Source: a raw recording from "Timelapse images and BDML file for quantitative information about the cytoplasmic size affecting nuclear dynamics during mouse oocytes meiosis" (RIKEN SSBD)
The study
The authors follow mouse oocytes with normal, experimentally halved or doubled cytoplasm through meiosis I by 3D confocal time-lapse, to test how cytoplasm size affects the acentrosomal spindle and chromosome alignment.

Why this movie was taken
It is one of several recordings of live oocytes listed as having doubled cytoplasm. Magenta: chromosomes (H2B-mCherry). Green: microtubule-organising centres (mNeonGreen-Cep192). Label names are inferred from companion recordings. The spindle is unlabelled and may be side-on, tilted or end-on. Single panel, a 53 µm field around the chromosomes, smaller than the cell; 0.133 µm per pixel. There are 87 frames; the interval is not recorded (3 or 5 min in other recordings, so about 258 or 430 min in all, inferred). Time of nuclear envelope breakdown is not recorded. Frames 7-9 are missing or incomplete and shown black. Each frame is a maximum projection of 28 planes 1 µm apart, lightly smoothed, with fixed contrast, so depth is lost. Stacks were apparently top-hat filtered and registered, so cytoplasm and overall drift are not shown. Sudden dimming may be loss of focus.

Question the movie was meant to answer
In an oocyte with doubled cytoplasm, how do the microtubule-organising centres and chromosomes arrange and move over the recording?

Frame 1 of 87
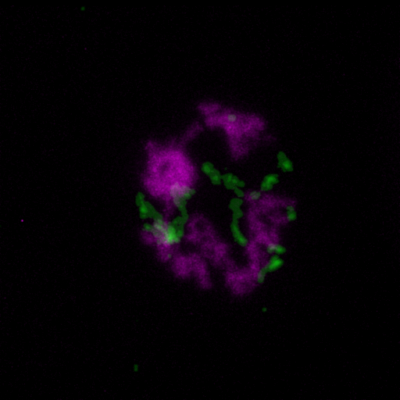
A mouse oocyte entering meiosis I has no centrioles, so it builds its spindle from many acentriolar microtubule-organising centres (MTOCs), here marked by Cep192, and from microtubules nucleated around its chromosomes, marked by H2B. In prophase, MTOCs collect on the large nucleus, the germinal vesicle. In other work, they loosen and dynein stretches them into ribbons along the nuclear envelope before it breaks down; kinesin-5 then fragments them further after breakdown, and they sort into two poles (PMC4501430) as the bivalents align between them. This oocyte has doubled cytoplasm around its chromosomes, so the experiment asks whether a larger volume alters pole assembly or loosens alignment.

The oocyte now appears to be at, or just before, envelope breakdown. Its chromatin is still diffuse and spread over about 20 by 25 µm, roughly germinal vesicle size, with no separate compact bivalents. One bright, ball-like mass with a dimmer centre is probably chromatin around a nucleolus. The MTOCs already form long, bent ribbons and short pieces across this same region, as expected of stretching on a nuclear surface; ribbons that seem to cross the interior may lie on its upper or lower face. Only a few tiny Cep192 spots sit farther out, and no poles exist yet. The envelope is unlabelled, so its integrity is inferred.

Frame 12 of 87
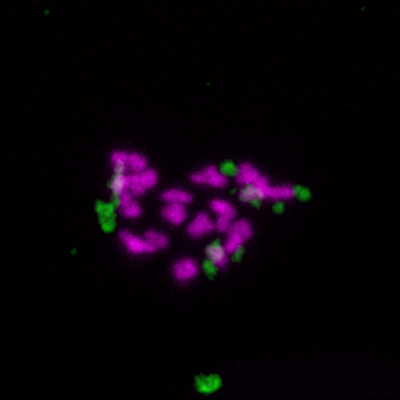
The oocyte has probably passed through envelope breakdown and is now in early prometaphase, its chromatin compacted into separate bivalents. The chromatin first drew in, from about 26 to 18 µm across by frames 4-6, while still blurred, and the nucleolus-like mass was gone. By frame 10 it had resolved into dense, discrete bodies; that step falls in the three missing frames, so its pace is not seen. H2B and Cep192 also fade together by about half over frames 1-5, which suggests poorer focus rather than loss of either protein and makes the early chromatin look more diffuse than it may be.

The MTOCs changed sooner: the ribbons broke into many small pieces by frame 3, as expected around breakdown. The Cep192 material then gathers again, into fewer, compact clumps by frame 10. These sit mainly around the chromosome edge in at least three groups, so the oocyte still has no two clear poles. Between frames 10 and 12 the chromosome group widened from about 20 to 25 µm, and one bivalent points outward with an MTOC at its tip. Microtubules probably couple the two and are pushing the assembly apart, though tilt could contribute.

A large MTOC has also entered the field from its edge, about 15 µm from the nearest bivalent. It probably lay in the surrounding cytoplasm, perhaps added with the extra cytoplasm.

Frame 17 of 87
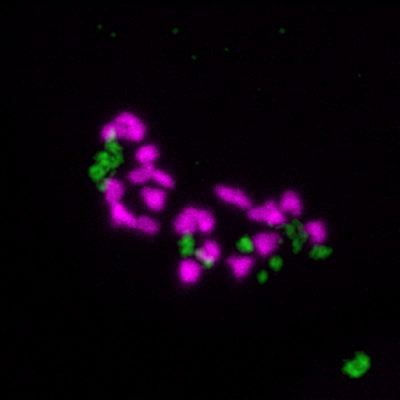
The oocyte remains in prometaphase, and its chromosome-MTOC assembly is stretching out before two clear poles have formed. The bivalents now span about 33 µm along their longest direction, up from about 25 µm. They form a bent band with a widening gap rather than a plate. The steady spread makes real elongation more likely than tilt alone, probably with microtubule motors pushing MTOC groups apart.

MTOC sorting is uneven. At one end, the Cep192 string gathers into one compact clump, with bivalents curved around it. At the other, several MTOCs stay separate. One from the edge of that group appears to pass between bivalents to its opposite side, probably carried along microtubules. A third clump sits among three bivalents, so the spindle may be multipolar.

The large outlying MTOC shifts toward the scattered end but remains about 16 µm from the nearest chromosome or MTOC, so it has not been captured.

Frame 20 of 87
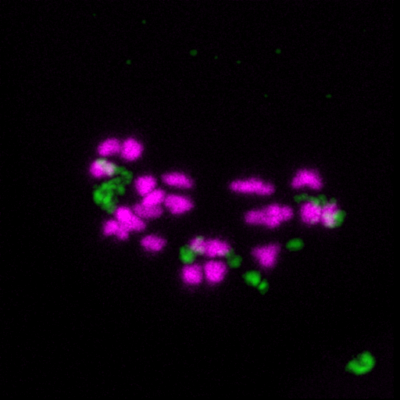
The oocyte is still in prometaphase, but its chromosome-MTOC assembly has almost stopped lengthening: the bivalents span about 34 µm, against 33 µm before. The assembly turns roughly 15-20° in the projection, and the elongated bivalent across the gap turns with the line joining the end MTOC groups. The unlabelled microtubules therefore probably link the two ends as one mechanical unit.

Within that unit, MTOCs continue to sort. In the middle group, two Cep192 clumps separate from about 3.5 to 6 µm and now flank one bivalent along its length, as if pulling it from both sides. This bipolar arrangement within the larger structure supports a multipolar or branched spindle, although stable attachment cannot be seen. Nearby, one MTOC passes a bivalent, at least in projection, and joins a smaller MTOC beyond it; another moves toward the scattered end.

Bivalents remain strung between the ends without a plate. The large outlying MTOC stays about 16 µm away, still uncaptured.

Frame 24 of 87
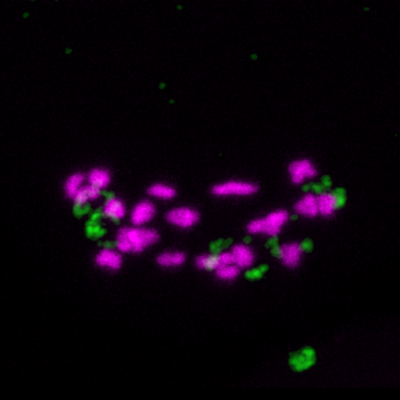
The oocyte remains in prometaphase and is still reorganising its poles, with only modest further elongation: the bivalents now span about 36 µm, up from 33-34 µm.

The middle MTOC pair did not hold its flanking arrangement. One Cep192 clump first stretches into a string along the bivalents, then gathers on their inner side. Its partner travels toward the scattered end and settles beside another bivalent, which now has an MTOC on each side. The earlier flanking therefore looks transient rather than a stable small spindle. The whole middle group also shifts toward the scattered end, perhaps as microtubule motors merge minor MTOCs into that future pole. At the opposite end, the compact Cep192 clump loosens into pieces among the bivalents, so sorting is not one-way.

Several inner bivalents lie elongated along the long axis, as expected under opposing pulls, but no plate forms. The large outlying MTOC moves mostly parallel to the assembly and comes somewhat closer, about 13 µm from the nearest MTOC, but is not captured.

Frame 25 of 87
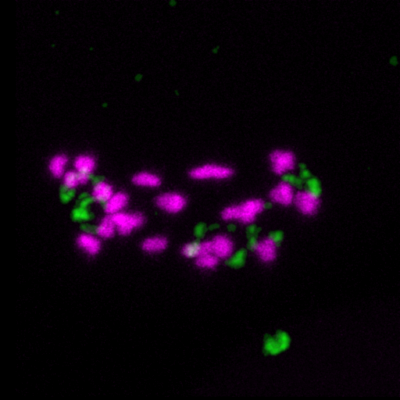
The oocyte is still in prometaphase and elongation has paused: the bivalents span about 36 µm, as before. Most of the displacement is shared by the assembly and the outlying MTOC, so it probably reflects whole-cell movement or imperfect registration rather than spindle forces. The outlier stays about 12-13 µm from the nearest MTOC, so this step shows no capture.

Against that shared shift, local rearrangement continues. One inner bivalent moves about 2 µm toward the compact-pole end, joining the chromosomes there, while its neighbours largely hold position. That independent movement suggests a pull by its own microtubule attachments. The bivalent recently flanked by MTOCs near the scattered end loses that symmetry as one MTOC slides around its edge, so this pairing too looks temporary, allowing for projection. The inner middle MTOC string separates into a clump and smaller pieces, while the middle group's outer MTOC becomes more compact, so clustering and fragmentation coexist. Bivalents remain distributed between the ends, without a metaphase plate.

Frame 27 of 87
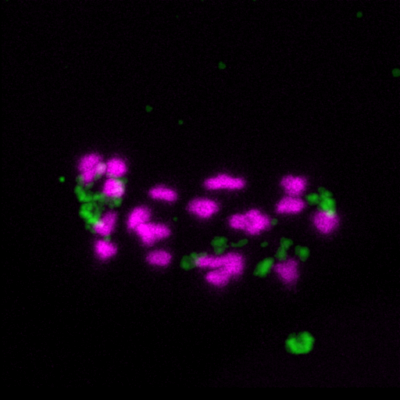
The oocyte is still in prometaphase, but several bivalents are now moving inward, possibly the first hint of congression. Relative to the long inner bivalent, a rounder one moves about 2.5 µm toward the scattered end over two frames. Two others draw away from the compact-pole group, opening a gap. The outermost bivalents at that pole also move inward, so the chromosome span shortens slightly, from 36 to about 35 µm. Microtubule pulls or motors acting on the chromosomes are probably responsible, though tilt could contribute to the shortening.

At the compact pole, the separate Cep192 pieces gather into a more continuous, branched mass beside the bivalents, partly reversing the earlier loosening.

In the middle group, the two MTOCs flanking a bivalent cluster move progressively apart, from about 6 to 10 µm. One now projects toward the compact pole, and the bivalents between them lie lengthwise. This renewed local bipolarity keeps a branched or multipolar spindle plausible. The outlying MTOC is about 11 µm from its nearest MTOC and still not captured.

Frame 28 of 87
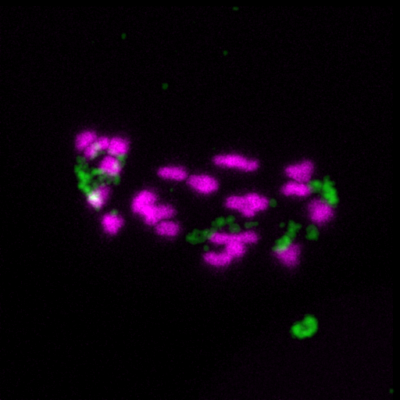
The oocyte is still in prometaphase, and its MTOCs continue sorting towards the ends without a plate forming. Beyond a shared displacement, the outer member of the middle MTOC pair moves about 2 µm towards the scattered end and meets another clump there, becoming one elongated mass over the edge of a bivalent. This supports gradual gathering of a future pole, probably by microtubule motors, and makes the local bipolar arrangement look temporary again. The remaining middle Cep192 clumps spread into an almost continuous string along the bivalent cluster.

The bivalents move individually rather than converging. The rounder inner one loses part of its earlier advance on the long bivalent and comes closer to its neighbour on the compact-pole side, so that movement was not sustained congression. One bivalent at the compact pole's edge does move inward, while its neighbour stays with the MTOCs. Such uneven motion suggests shifting attachments, although depth is hidden.

The chromosome span remains about 34-35 µm. The outlying MTOC changes shape but stays about 11 µm from its nearest MTOC, uncaptured.

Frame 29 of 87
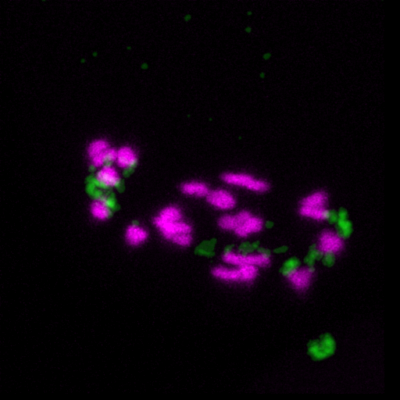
The oocyte is still in prometaphase, but its inner bivalents are drawing together while its ends stay apart, a stronger sign of congression than before. After allowing for a shared displacement and slight rotation, the bivalent cluster nearer the compact pole and the inner bivalent group on the scattered side approach each other from about 13-14 to 9-10 µm. The overall chromosome span remains about 35-36 µm, so shortening or tilt of the whole assembly does not explain this. Motors and changing microtubule attachments probably do, but one step cannot show whether it will last.

One bivalent leaves the compact-pole group, its distance from the nearest bivalent there growing from about 4 to 6 µm, with a small Cep192 spot on its edge moving with it. Four or so bivalents stay behind around the pole.

Near the scattered end, the recently merged MTOC appears to split: one part stays on its bivalent while the other joins the end group. The middle Cep192 string breaks up again. The outlier remains about 11 µm away, uncaptured.

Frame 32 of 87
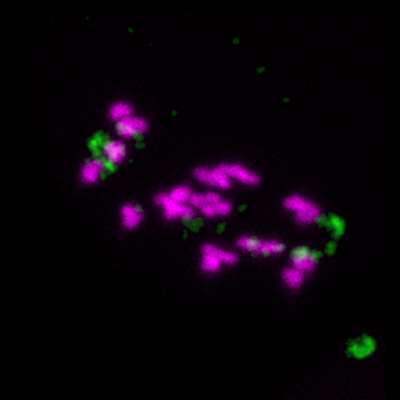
The oocyte is still in prometaphase, and the inward movement of its inner bivalents has now lasted several frames, so congression is probably under way. The inner cluster on the compact-pole side closes steadily on its scattered-side neighbour, from about 9 to 5 µm between centres. The MTOC ends stay about 32-33 µm apart while the assembly turns roughly 12°, so overall shortening is not the cause.

Congression is uneven. The bivalent that left the compact pole keeps its Cep192 spot and goes from about 6 to 8 µm from its nearest former neighbour, but four bodies remain around that pole. Two bivalents formerly side by side slide apart along the long axis, from about 2.5 to 6 µm; the one moving toward the scattered end carries Cep192 material on it. Unequal microtubule pulls, perhaps from this MTOC, would explain that. Three bodies still sit at the scattered end.

The outlying MTOC moves away, to nearly 14 µm from the nearest MTOC, weakening the case for imminent capture.

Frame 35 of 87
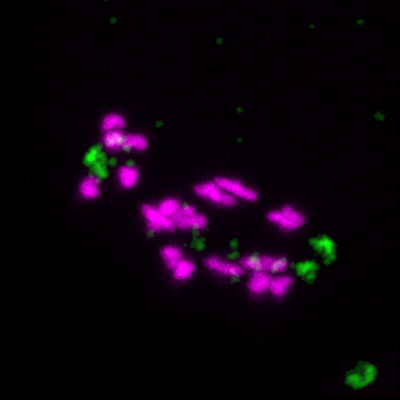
The oocyte is still in prometaphase, and more bivalents are leaving the ends, so congression has continued, though without a plate. The bivalent that left the compact pole first goes from about 8 to 12 µm from its nearest former neighbour and steadily closes on an inner bivalent, from about 12 to 2.5 µm. Another starts inward from that pole's MTOC, and the scattered-end bivalents also draw inward while the MTOC ends stay roughly 32 µm apart. Motors on the chromosomes and microtubule attachments probably drive this.

The inner cluster, however, drifts slightly toward the compact pole, so movement is not uniformly centripetal. Several inner bivalents lie lengthwise, consistent with opposing pulls.

Both ends now look more pole-like. Cep192 at the compact end condenses into one clump, and the scattered-end string gathers into two clumps about 3.5 µm apart, now outside the bivalents. Small MTOC pieces persist between the chromosome groups, so sorting is incomplete. The outlier is now about 16 µm from the nearest MTOC, making capture less likely.

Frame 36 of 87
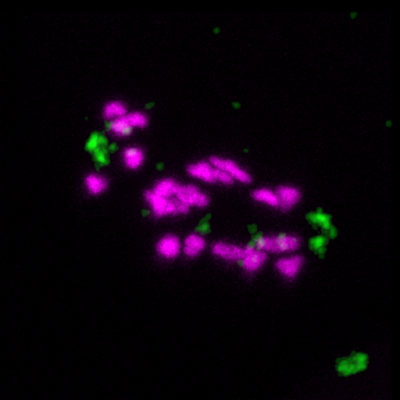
The oocyte is still in prometaphase. Its bivalents keep moving independently between MTOC ends that stay about 32 µm apart, so the apparent shift of the whole assembly is mostly shared drift and a slight rotation rather than elongation.

Near the scattered end, two adjacent bivalents separate from about 3 to 5 µm. One moves about 1.5 µm farther from that pole and meets an elongated inner bivalent, while the other keeps its distance. Another overlapping chromosome mass there resolves into two bodies, one of them farther inward. Unequal microtubule pulls probably explain this, although rotation in depth could help separate overlapping bodies. At the compact pole, the bivalents have not clearly advanced inward, so congression remains uneven and there is no plate.

MTOC sorting continues: two small middle clumps move about 2 µm toward the scattered end and join Cep192 material on a bivalent, while that end's two main clumps link into an arc. The outlier remains about 16 µm away, uncaptured.

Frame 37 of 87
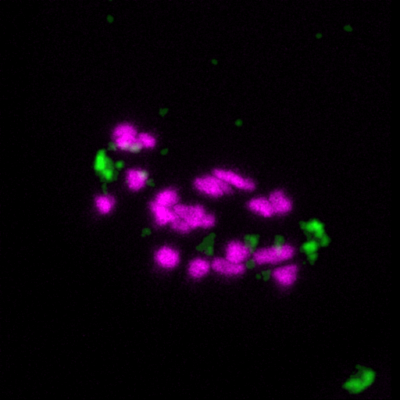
The oocyte is still in prometaphase, but its assembly now shortens slightly. Beyond a shared drift, the MTOC ends come closer, from about 32 to 30 µm, and the chromosome span falls from about 34 to 32 µm. One step cannot separate real pole approach from tilt in depth, so this may not last.

A rounder bivalent near the scattered end shows the clearest independent movement: it shifts about 3.5 µm inward and across, from the outer end of an elongated inner bivalent to a position alongside it. Its neighbours move much less, so motors or unequal microtubule pulls probably act on it individually. At the compact pole, the outermost bivalent closes up against its neighbour, but the bivalents there remain next to the pole, with no plate.

The Cep192 material overlying the scattered-side bivalents separates into several small clumps between them, partly undoing the recent gathering, while both main end MTOCs stay compact. The outlier is now about 17-18 µm from the scattered pole, still uncaptured.

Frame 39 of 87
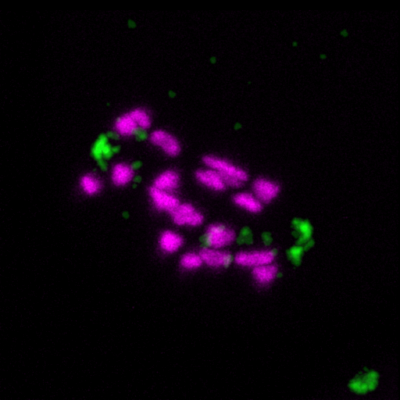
The oocyte is still in prometaphase, but congression has resumed at the compact pole and the inner bivalents are drawing together. One bivalent breaks away from the pole-side mass it was touching, moving from about 6.5 to 8 µm from the pole MTOC. By frame 39 it lies elongated, pointing inward, which suggests that it has gained opposing microtubule attachments or that motors are pulling it toward the middle. Its former neighbours resolve into two bodies and stay behind, as do two others that keep their distance from the MTOC, so release from this pole is still one at a time.

The scattered-side bivalents move about 1-1.5 µm farther from their pole, and chromosomes along both sides of the central gap close up by about 2-3 µm. The MTOC ends stay about 29 µm apart, so the earlier shortening has held and does not by itself explain this convergence. No plate has formed.

Both end MTOCs remain compact, while small Cep192 clumps persist among the scattered-side bivalents, one now overlapped by the rounder bivalent. The outlier remains uncaptured, about 19 µm away.

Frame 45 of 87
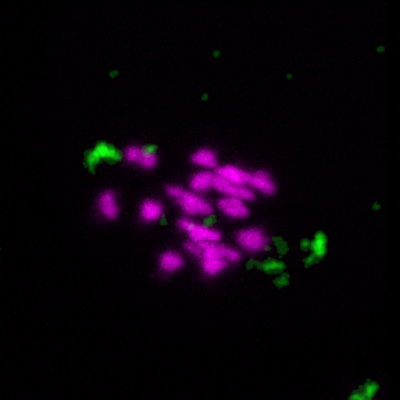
The oocyte is still in prometaphase, but most bivalents have now gathered into a crowded central mass, so congression has advanced clearly. The chromosome span falls from about 29 to 24 µm while the main MTOC ends stay 29-31 µm apart, which argues against simple shortening of the assembly. The central gap closes, and many bivalents lie parallel along the pole-to-pole axis, as expected if their homologues are becoming attached to opposite poles. The mass is still too broad and irregular to be a metaphase plate.

At the compact pole, two bivalents leave a third, mainly over frames 41-43, and join the mass. The third, carrying a Cep192 spot, moves out to about 7 µm, then returns to about 5 µm, so a pull toward that pole probably still dominates. Another moves from about 4 to 10 µm from that MTOC; its outer neighbour lags.

The scattered pole loosens: its two clumps separate from about 3.5 to nearly 7 µm as its bivalents move inward. The outlier, about 20 µm away, remains uncaptured.

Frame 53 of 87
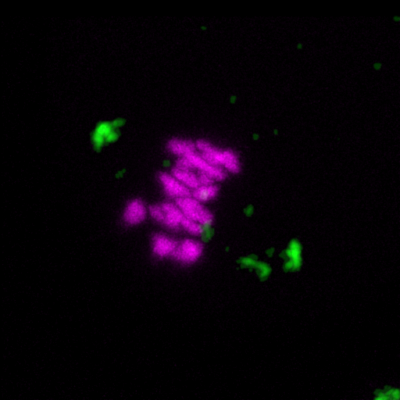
The oocyte has now formed a metaphase-like plate, with one bivalent still out of line. The bivalents' spread along the pole-to-pole axis falls from about 23 to 12 µm while the MTOC ends stay about 30 µm apart, so congression, not spindle shortening, made the plate. Most bivalents lie parallel to that axis, suggesting attachment to opposite poles, though tension cannot be seen.

The bivalent beside the compact pole leaves early, by frame 48, and its Cep192 spot stays behind and joins the pole MTOC; the poleward pull was therefore temporary. The round bivalent near the scattered pole also joins the mass. By frame 52 the gaps largely close, but one rounded bivalent then slips about 5 µm off the plate centre toward the compact-pole side.

MTOC sorting continues: a central piece approaches the compact pole (12 to 5.5 µm), probably carried by motors along microtubules, and the scattered pole's clumps draw closer (about 7 to 5 µm). Other pieces remain near the plate. The outlier, over 20 µm away, remains uncaptured.

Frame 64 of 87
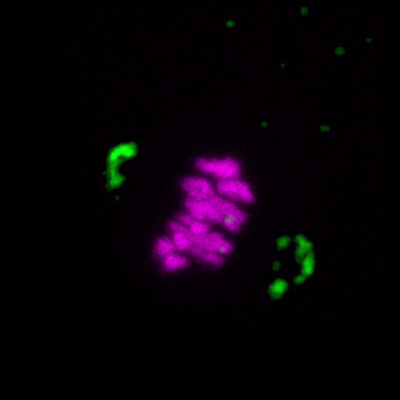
The oocyte holds a metaphase-like state with no homologue separation, but its plate remains dynamic. The bivalents span about 10 µm along the pole axis, against 12 µm before, between MTOC ends about 28-30 µm apart. The rounded bivalent draws in by frame 55; apparently the same one stands out again over frames 57-59, then settles against the plate edge by frame 62. This in-and-out movement suggests imbalanced or shifting microtubule attachments. The pole axis swings roughly 10° one way and back about 20°, with the plate turning alongside, so the spindle probably rotates as one unit.

The large Cep192 piece beside the plate travels to the scattered pole, from about 8 to under 4 µm by frame 59, as expected of motor-driven sorting. Two small spots still overlie the plate. From frame 60, the compact MTOC broadens from about 4 to 6 µm while the opposite clumps form an open ring. The poles are probably widening, or tilt is exposing broad, ring-like poles. The outlier leaves the field after frame 53, with no capture seen.

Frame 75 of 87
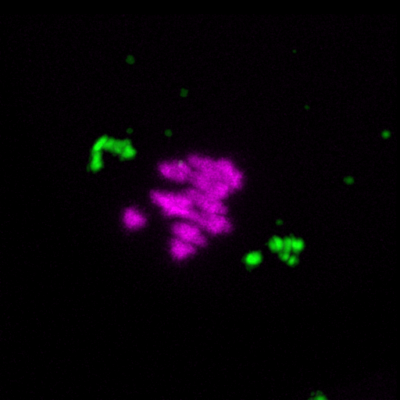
The oocyte is still in a metaphase-like state without visible homologue separation, but its alignment is weakening. A rounded bivalent at the plate's edge, possibly the earlier straggler, protrudes by frame 69 and separates by 71. It lies farthest out at frame 74, about 6.5 µm off the plate centre along the pole axis and 8.5 µm from the compact-pole MTOC, against about 13 µm at frame 69; by 75 it is slightly farther in. A lost or unbalanced attachment on the spindle's flank probably lets it move poleward.

The remaining bivalents also stagger, opening gaps on that side, and the spread of all bivalents along the axis grows from about 10 to over 12 µm. Rotation in depth probably contributes, because the MTOC ends also close from about 28 to 26 µm at frames 74-75 and the plate looks narrower. There is no spindle elongation suggesting anaphase. Poles and plate swing roughly 20° together, then back.

The scattered pole's open ring collapses into a cluster plus one clump about 5 µm away, so pole focusing remains incomplete; the compact pole stays a bent ribbon. A Cep192 body re-enters at the field's edge about 20 µm from the scattered pole, perhaps the earlier outlier, still uncaptured.

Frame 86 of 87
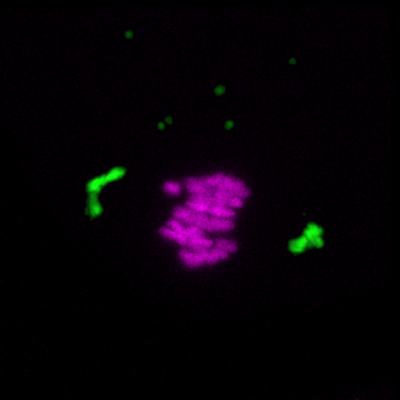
The oocyte restores its alignment but does not enter anaphase within this interval. The rounded straggler returns, from about 5.5 µm off the plate centre at frame 75 to about 4.5 µm at 77 and 3.5 µm at 79-80, then merges with the plate edge by 83-84. It probably regained balanced attachments. In frame 86 a smaller body stands about 5 µm out at the plate's opposite edge, again on the compact-pole side. It may be another bivalent, part of one, or the same one moved by rotation in depth, so alignment is still not secure.

The scattered pole finally focuses: its separate clump joins the main cluster by about frame 78, and the group shrinks from roughly 8 to 5 µm across. The compact pole stays a bent ribbon, now the broader of the two.

Poles and plate turn roughly 25° together after frame 82. Pole separation stays about 27-28 µm and the bivalents lie lengthwise between the poles, with no central gap, consistent with metaphase tension. The outlying Cep192 body is out of view except for its edge at frame 80, about 19 µm from the scattered pole, with no capture seen.

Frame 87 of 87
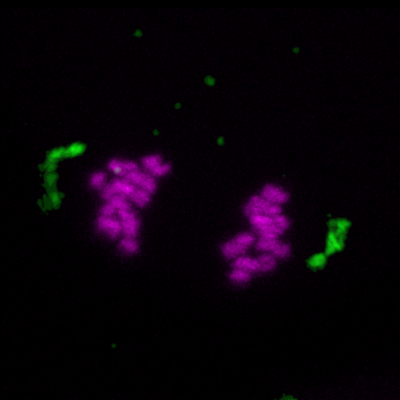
The oocyte has entered anaphase I: between the last two frames, the single plate becomes two chromosome sets with centres about 18 µm apart. APC/C has probably triggered destruction of securin and cyclin B, freeing separase to cut arm cohesin so homologues part.

Each set moves from about 14 to 10 µm from its MTOC pole, while the poles separate from about 28 to 37 µm. Poleward movement and spindle elongation therefore occur together, probably through shortening kinetochore fibres and sliding midzone microtubules.

The small misaligned body did not prevent anaphase; a similar body now leads the compact-pole set. In other work, meiosis I proceeds despite rare misaligned bivalents (PMC3898714), so this alone shows neither a failed checkpoint nor an effect of extra cytoplasm. One body in each set trails inward, but no bridge spans the gap. The two sets carry roughly similar H2B signal, about 54% and 46%, but chromosomes cannot be counted, so equal partition cannot be judged.

Both poles broaden, and part of the compact one dims, suggesting MTOC loosening. A Cep192 body at the field's edge stays about 21 µm from the scattered pole, uncaptured. Polar body extrusion is not seen.

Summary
The mouse oocyte builds its meiosis I spindle without centrioles. Acentriolar MTOCs (Cep192) sort into poles while unlabelled microtubules and motors move the bivalents (H2B). Times assume 3 or 5 min per frame. At the start, MTOC ribbons lay over diffuse chromatin of germinal vesicle size. The ribbons broke into small pieces by frame 3 (6 or 10 min), and by frame 12 (33 or 55 min) the pieces had gathered into clumps and bivalents had condensed, partly within three missing frames. The assembly then stretched, reaching a chromosome span of about 36 µm by frame 24 (69 or 115 min), with several MTOC groups and no plate. Sustained congression began around frames 29-32 (84-93 or 140-155 min), and a plate formed by frame 53 (156 or 260 min) while the poles stayed about 28-32 µm apart. Bivalents left and rejoined the plate until frame 86. At frame 87 (258 or 430 min), homologue sets lay about 18 µm apart and the poles about 37 µm apart: anaphase I. So large a jump in one step is fast, so an unrecorded gap is possible; another doubled oocyte also goes from one plate to two sets, about 14 µm apart, in its last step.

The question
The movie answers partly. MTOCs break from ribbons into pieces and regroup as clumps (frames 1-12), then sort unevenly: one end compacts early (frames 17-35, with setbacks), while the other stays split (frame 45) and focuses only around frames 78-86. Small pieces travel to both poles, but one large outlier is never seen to be captured. Bivalents first spread between the ends (frames 17-25), gather individually (29-45), form an unstable plate (53-86) and separate (87). Spindle microtubules, attachments and depth are not visible. In the companions, two other doubled oocytes still had split poles late in the recording, whereas one sparsely sampled electrofusion control kept most Cep192 in two clumps at metaphase. This oocyte ends with focused poles too, so doubled oocytes vary and nothing here can be attributed to cytoplasm size.

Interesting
1. A large MTOC stays outside the spindle, about 11-12 µm from the nearest MTOC at closest (frames 27-29), then moves away. Another doubled oocyte also begins with three large far MTOCs that leave the field unjoined; none was seen in the control's field. It may lie beyond the reach of spindle microtubules, or nucleate its own: cytoplasmic MTOCs are reported to help orient mouse oocyte spindles (PMC13588283). Its separation is clear in projection; the cause is not. Label microtubules and ablate it.

2. The assembly elongates to nearly its maximum prometaphase length before most bivalents congress. From frame 24 to the plate, the chromosome spread along the pole axis falls from about 35 to 12 µm while the poles stay 28-32 µm apart. Elongation and congression may be separable processes. Moderately sure, since tilt affects lengths. Measure both in 3D under partial kinesin-5 or chromokinesin inhibition.

3. Bivalents repeatedly leave the plate toward the initially compact pole (frames 52-86), by up to about 6.5 µm at frame 74, and anaphase is seen one frame after a small body stood out. This could reflect unequal pole pulling; the late body need not mean a weak checkpoint, because meiosis I normally tolerates rare misaligned bivalents (PMC3898714). The excursions are fairly sure; their identity and cause are not. Track kinetochores in 3D with a Mad2 reporter, and compare cytoplasm sizes.

